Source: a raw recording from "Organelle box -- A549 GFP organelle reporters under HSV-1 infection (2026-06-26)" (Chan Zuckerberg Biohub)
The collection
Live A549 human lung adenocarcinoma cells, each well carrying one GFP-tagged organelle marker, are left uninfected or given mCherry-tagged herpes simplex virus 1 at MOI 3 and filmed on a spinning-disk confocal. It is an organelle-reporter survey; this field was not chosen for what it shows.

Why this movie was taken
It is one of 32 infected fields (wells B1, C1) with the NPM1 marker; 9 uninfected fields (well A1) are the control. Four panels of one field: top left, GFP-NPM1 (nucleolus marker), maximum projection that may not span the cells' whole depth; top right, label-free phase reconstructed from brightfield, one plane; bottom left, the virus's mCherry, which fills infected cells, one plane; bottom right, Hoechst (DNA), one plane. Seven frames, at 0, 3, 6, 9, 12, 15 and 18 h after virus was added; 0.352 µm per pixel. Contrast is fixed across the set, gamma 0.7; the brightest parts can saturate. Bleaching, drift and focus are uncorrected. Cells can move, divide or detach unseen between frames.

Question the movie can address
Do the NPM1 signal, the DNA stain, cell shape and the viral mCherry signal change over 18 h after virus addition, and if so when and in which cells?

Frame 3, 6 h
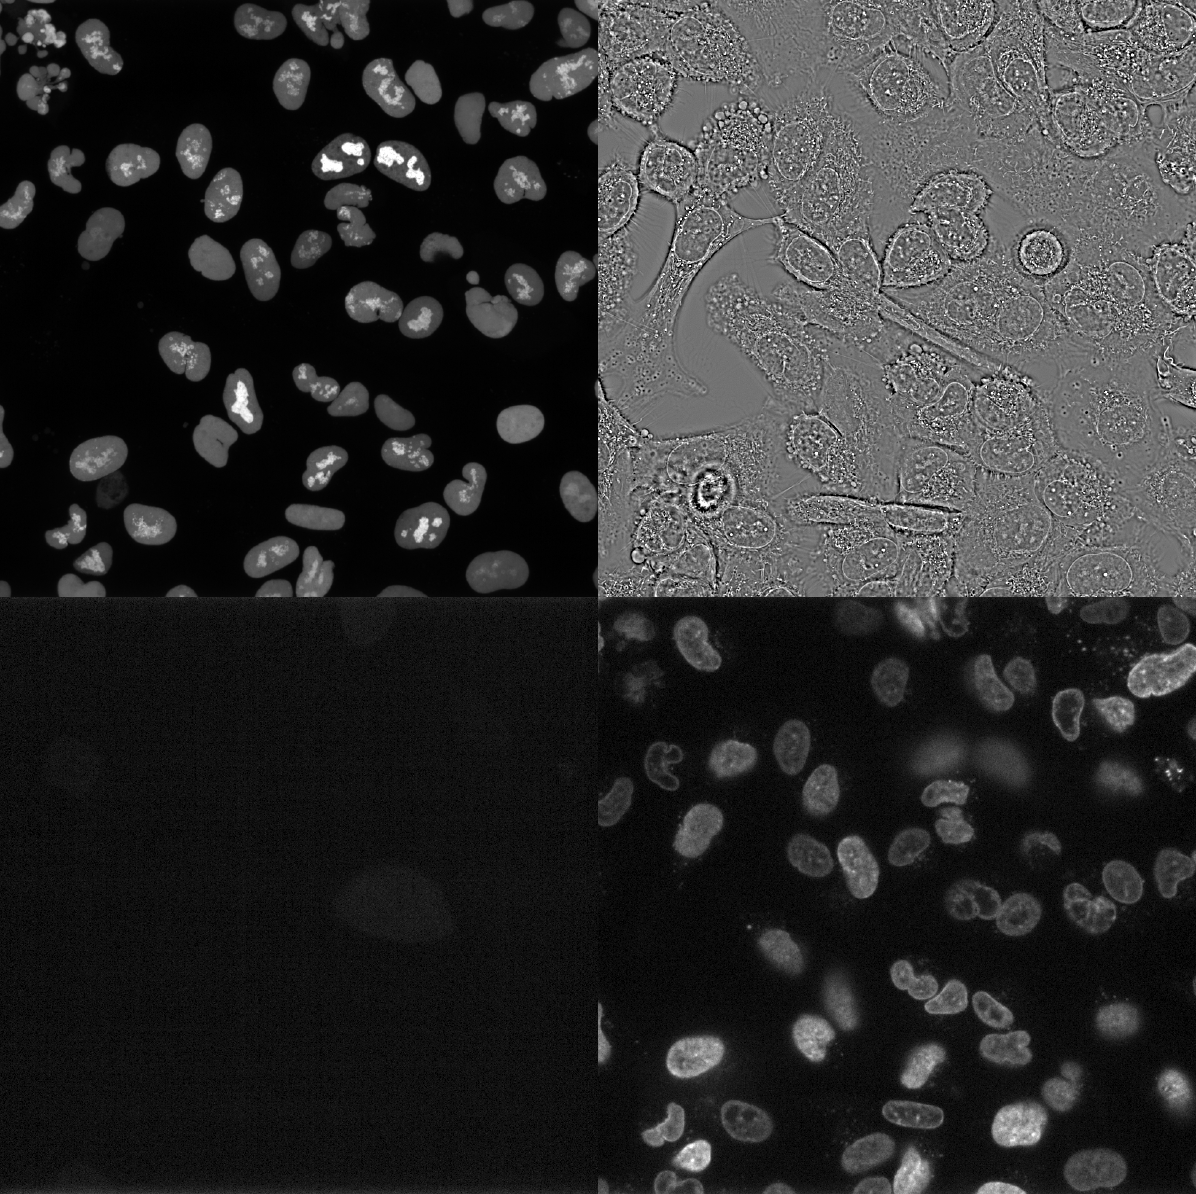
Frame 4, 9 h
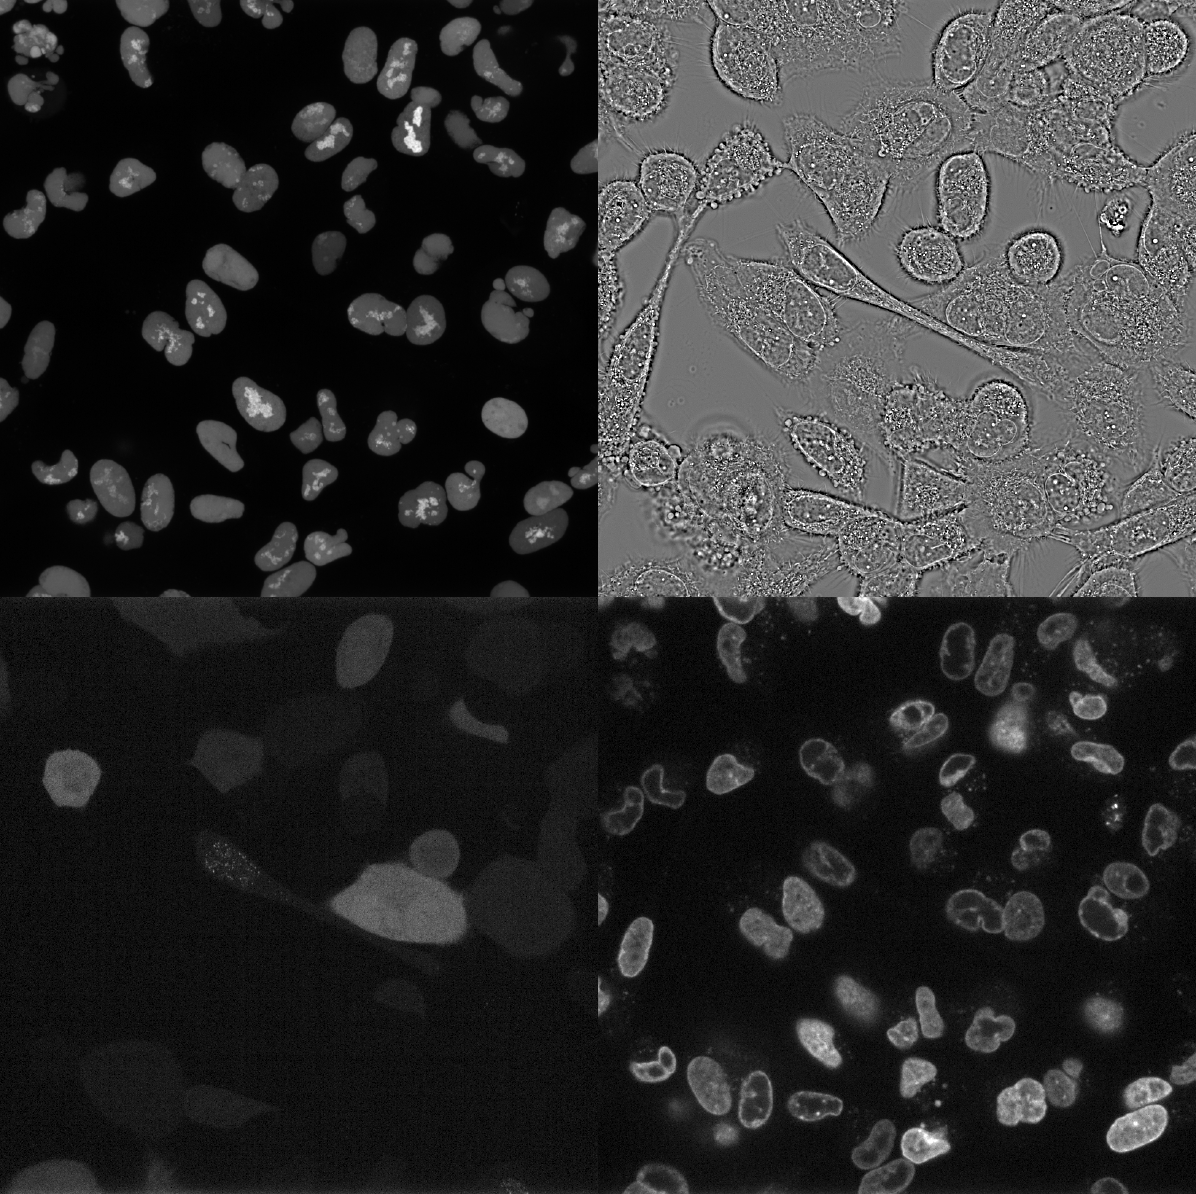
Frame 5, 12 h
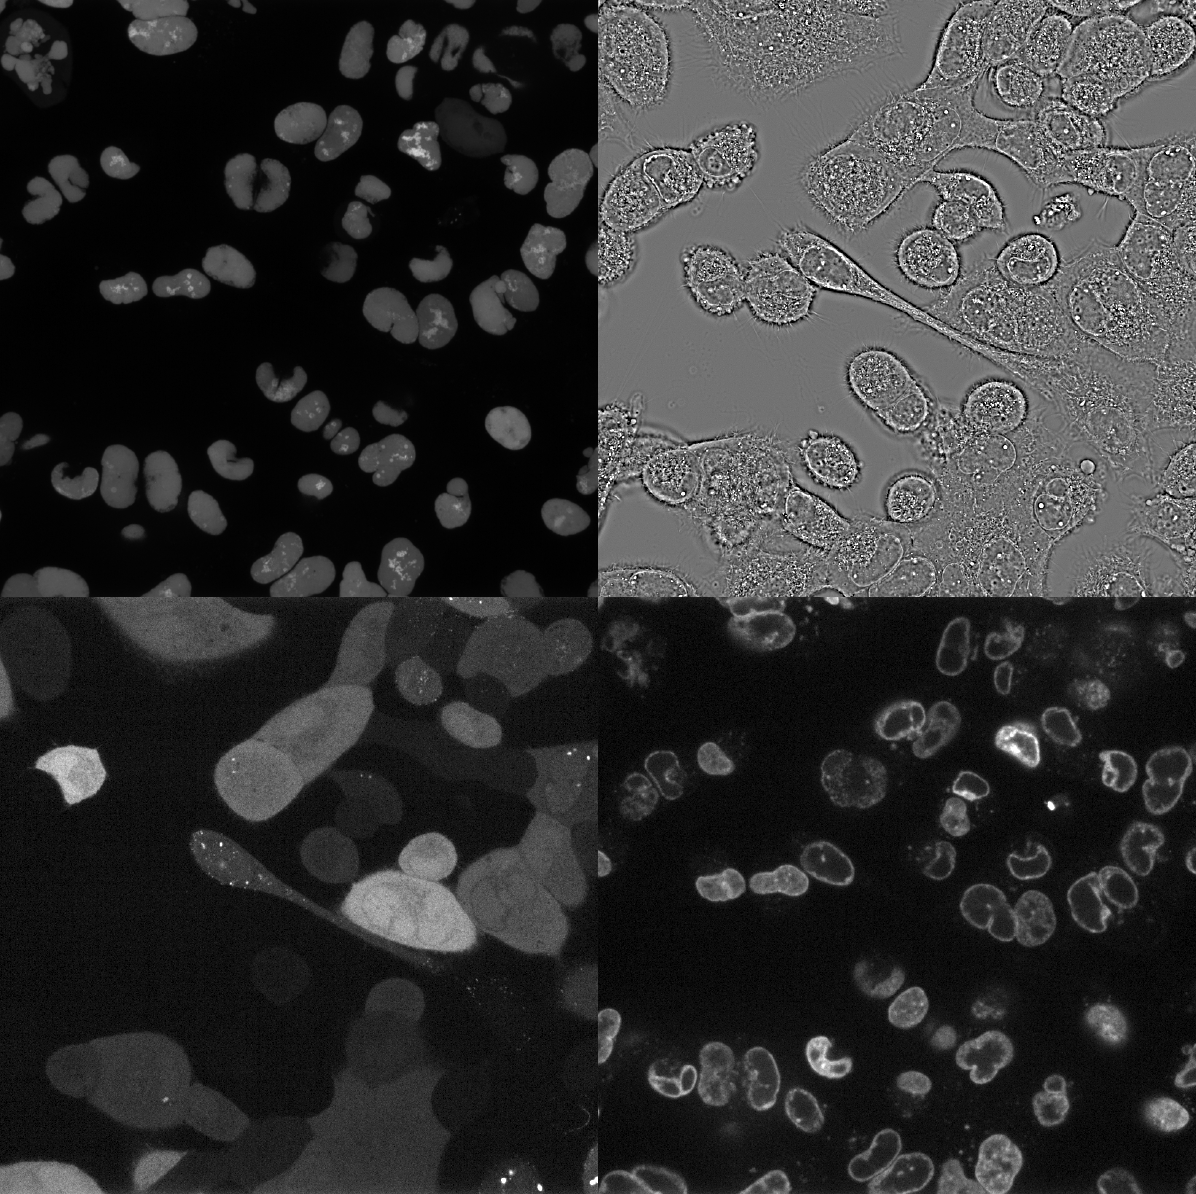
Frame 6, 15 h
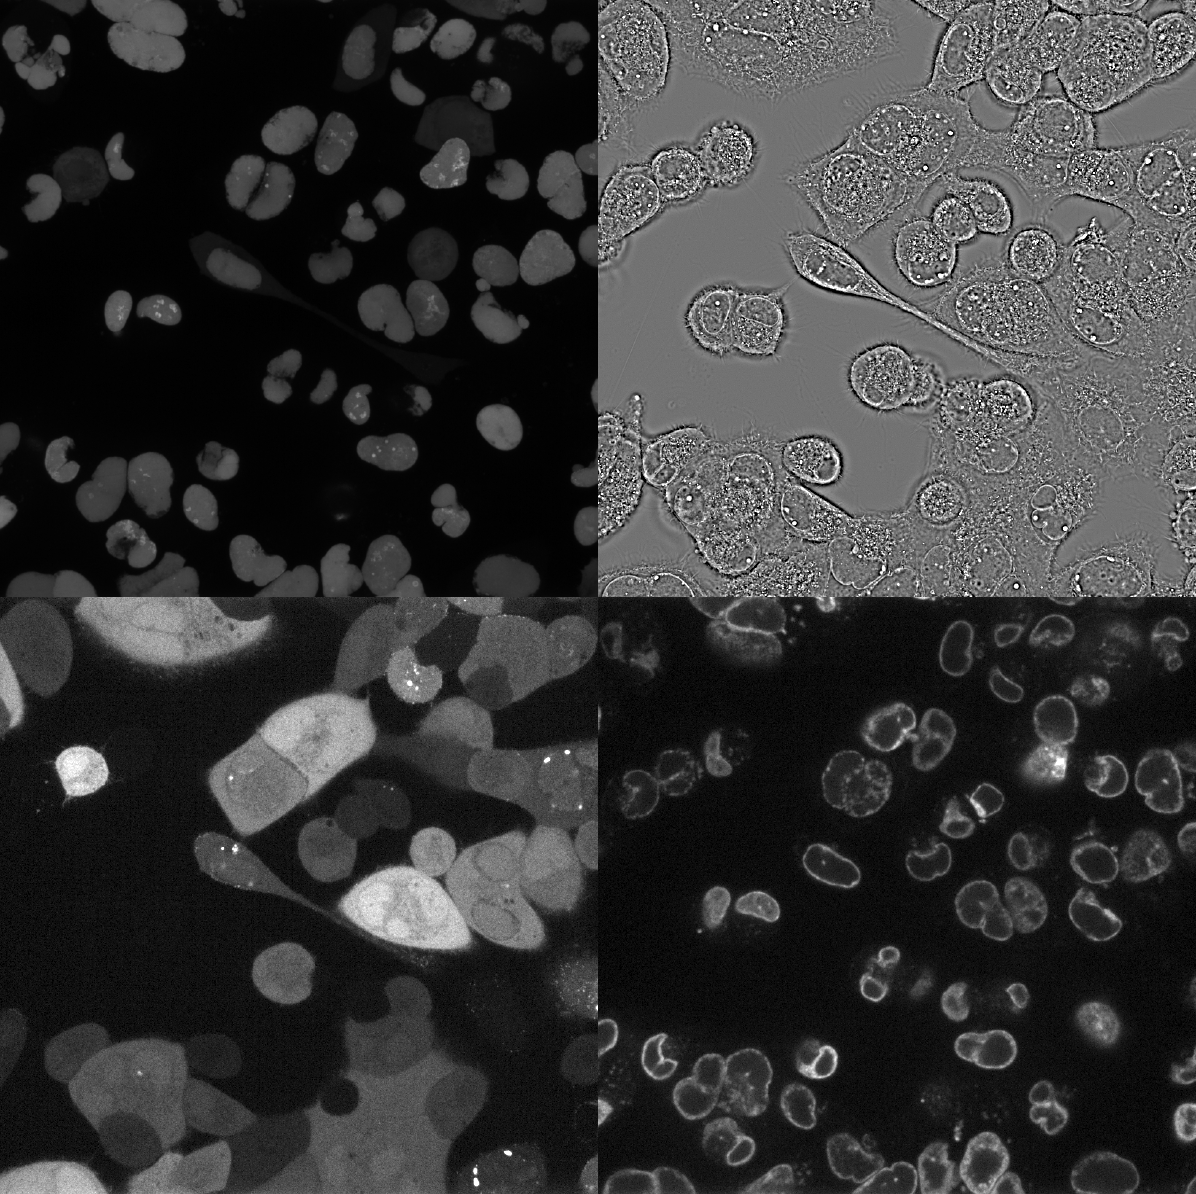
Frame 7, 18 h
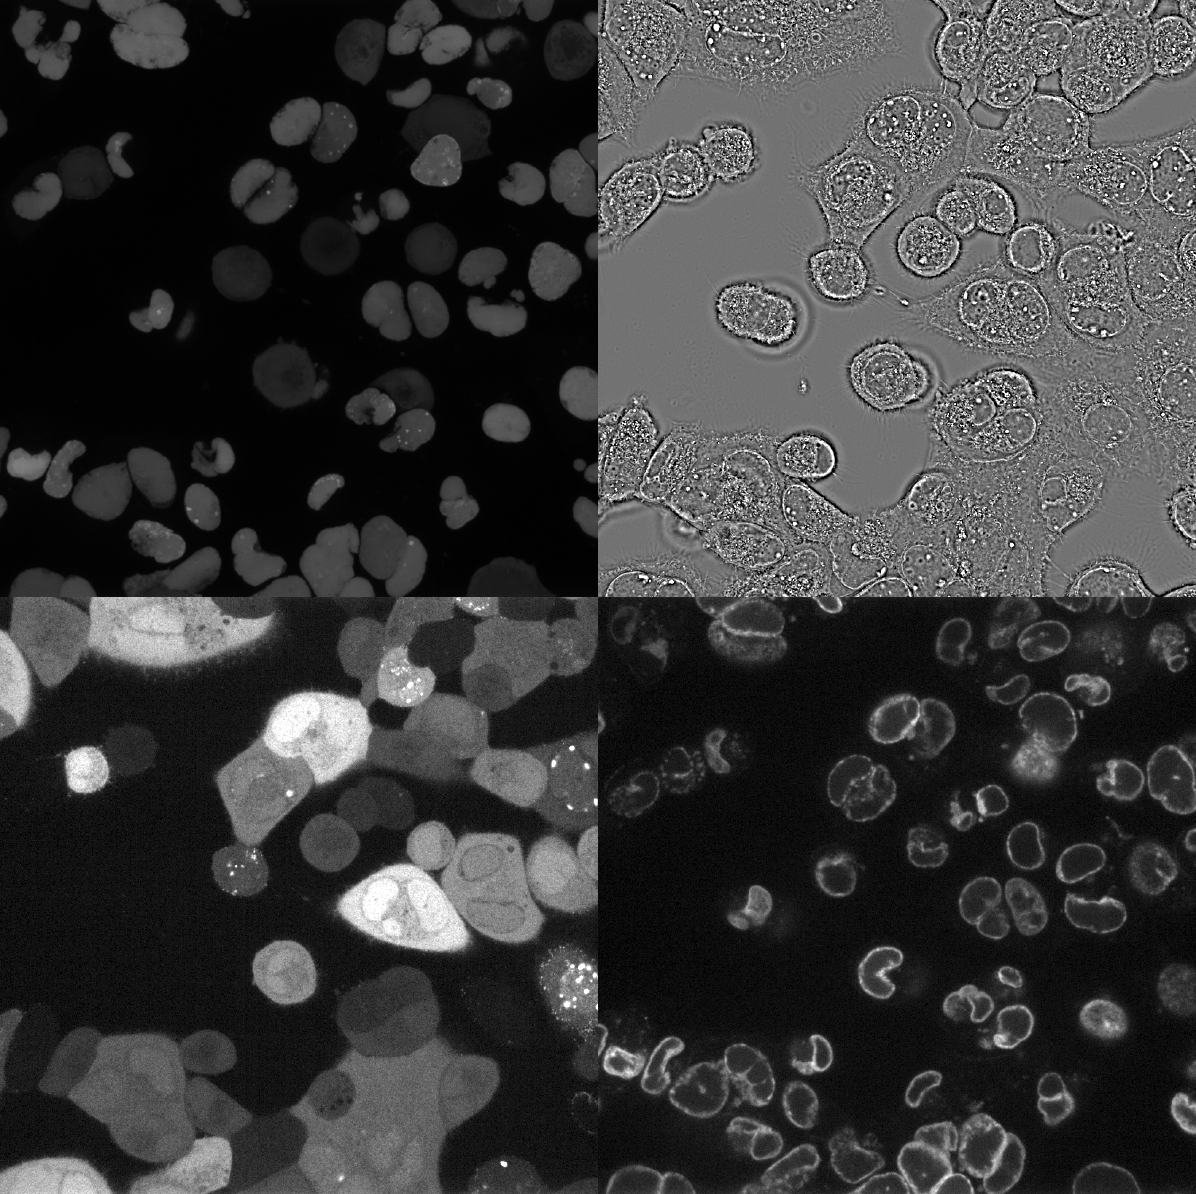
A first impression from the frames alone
Viral mCherry becomes enriched in nuclei that still retain NPM1. Seen: mCherry is roughly even or only slightly structured at 12 h, then brighter in nuclei than cytoplasm at 15 h and clearly so at 18 h; NPM1 stays nuclear in these cells. Inference: late import, binding to viral compartments, or loss of cytoplasmic mCherry. Together with the NPM1-spilling cells this suggests two late courses that brightness does not predict: one with a barrier or binding retained and one without. The background describes mCherry only as filling the cell, so nuclear enrichment is not explained.

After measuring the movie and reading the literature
Viral mCherry slightly enriches nuclei, whatever NPM1 does
Late in herpes infection the virus's red protein is often about 1.2 times brighter in the nucleus than around it, but in the cells measured this occurred as often after nuclear NPM1 had spilled out (14 of 15 cells) as when it was retained (17 of 21), so it does not mark a separate fate.

The tests that would settle the mechanism cannot be run here: the mCherry construct is unnamed, controls contain no mCherry, and mCherry is one plane. What can be tested is whether nuclear mCherry goes with retained NPM1. It does not.

The first reader saw viral mCherry become brighter in nuclei than in cytoplasm at 15-18 h in cells that keep NPM1, and proposed two late courses. The enrichment is there, with edges on the Hoechst rings, but small: 1.20, 1.29 and 1.22 in the three named cells at 18 h, the first two being lower limits because of clipping. It is not universal: an automated nucleus-versus-ring measure exceeds 1.1 in 15 of 25 retaining nuclei at 18 h.

Timing is mixed. N/C rose between 12 and 18 h in 4 of 4 retaining cells followed, which favours the reader. Yet 10 of 11 cells were already at 1.10 or more when first measured at 9-12 h, and the automated medians show no steady trend (1.14, 1.12, 1.22, 1.15). Cytoplasmic mCherry did not fall in the named cells.

The refuting case that the reader named is common. Of 15 NPM1-spilled cells in four infected fields, 14 exceed 1.1, against 17 of 21 retaining cells; medians are 1.26 and 1.25, difference CI -0.10 to 0.13. In seven cells followed through the spill, mCherry N/C changed by 0.16 or less in six, and one lost its excess. Against the brightest cytoplasm the counts weaken to 8 of 15 and 15 of 21, so a small tendency towards retaining cells is not excluded, but mutual exclusivity is.

Inferred: the mCherry is soluble and settles where there is free space. Within retaining nuclei it is anticorrelated with Hoechst (median rho -0.42, 87 nuclei), as expected once HSV-1 clears chromatin from the interior (PMC8673650), and uneven free protein has been read as accessible volume (PMC3158749). Free EGFP was equal across compartments in uninfected cells (PMC2843706), so weak binding remains possible.

Could processing produce it? mCherry is a single plane, not a projection or average, so projection cannot create the ratio; plane and cell shape could contribute, and cytoplasm alone varies by 1.05, up to 1.14. Gamma was removed. The GFP projection affects only the retained/spilled sorting. Three-hour gaps hide the order of events.

No paper accompanies the record and I found no report of this exact ratio, but its kind is ordinary, so I score it low.

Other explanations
1. Single-plane geometry or vesicle-filled cytoplasm. For: mottled perinuclear cytoplasm; medians fall to 1.19 and 1.12 against the brightest cytoplasm. Against: sharp outlines on Hoechst rings and enrichment in broad syncytia. Needs z-stacks, not available. About 20% as main cause.

2. Weak binding to viral compartments or a nuclear-affine construct. For: signal is highest in Hoechst-poor interior; 4 of 4 retaining cells rose from 12 to 18 h. Against: strong cytoplasmic fill; 6 of 7 cells unchanged when NPM1 spilled. Binding could survive a spill, so not excluded. Needs the construct or ICP8 stain. About 15%.

3. Regulated late import. For: the same 12-18 h rise. Against: 10 of 11 cells already at 1.10 or more at 9-12 h, no steady trend in automated nuclei. About 5%.

4. Loss of cytoplasmic mCherry. Against: cytoplasm brightens in the named cells, about fourfold in the brightest. Under 3%.

5. Two courses separated by mCherry location. For: one of 7 spills lost the excess; stricter reference gives 15 of 21 against 8 of 15. Against: medians 1.25 and 1.26, CI -0.10 to 0.13. Mutual exclusivity is refuted; a weak tendency up to about 0.15 is not. About 5%.

6. GFP bleed-through: excluded.

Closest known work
Nearest: PMC2843706 (opened, passages): free EGFP equal between nucleus and cytoplasm in COS-7 confocal sections, EGFP-LC3 about 1.8-fold nuclear. Same kind of measurement; no infection. Left as new: only the ratio in HSV-1-infected A549 cells and its indifference to NPM1 spill.

PMC3158749 (opened, passages): uneven equilibrium distribution of free EYFP read as accessible volume. Same mechanism; no infected-cell ratio in the passages read.

PMC8673650 (opened, passages): HSV-1 enlarges chromatin-poor nuclear space where VP26-mCherry capsids concentrate. Same remodelling; capsids, not filling mCherry.

PMC6584977 (opened, passages): HSV-1 impairs nuclear pores and envelope, seen by electron microscopy. Possible basis of NPM1 spill; no live NPM1 or mCherry in the passages read.

PMC13757682 (opened, passages): review; NPM1 leaves nucleoli, chromatin marginalises. mCherry partition not seen in the passages read.

PMC4482649 (opened, passages): HSV-1 with mCherry in kinase genes; passages read give no mCherry localisation.

PMC5378911 (abstract only): chromatin marginalisation.

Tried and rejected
- First ROI set had cytoplasmic discs off the cell or on a neighbour (ratios up to 2.88). Bad discs and one nearly mCherry-negative cell were removed before; group medians were 1.23/1.23 before, 1.24/1.26 after. A check counted several nuclei of one cell separately; a check collapses to cells.
- ROIs were hand-placed and not blinded; the automated ring measure avoids that but covers only NPM1-retaining nuclei.
- First registration script failed; redone in a check.
- N/C against cytoplasmic brightness: rho -0.37, p 0.02, against the reader's 'brightness does not predict'; clipping of the brightest nuclei biases this, so not relied on.
- mCherry-GFP correlation inside nuclei (rho 0.47) compares one plane with a projection; not used.
- GFP N/C is from a maximum projection and used only to sort retained from spilled.
- One B1_4 cell left out of the spill pairs because its 12 h cytoplasmic GFP disc was ambiguous; its mCherry N/C was 1.25, 1.21, 1.14.

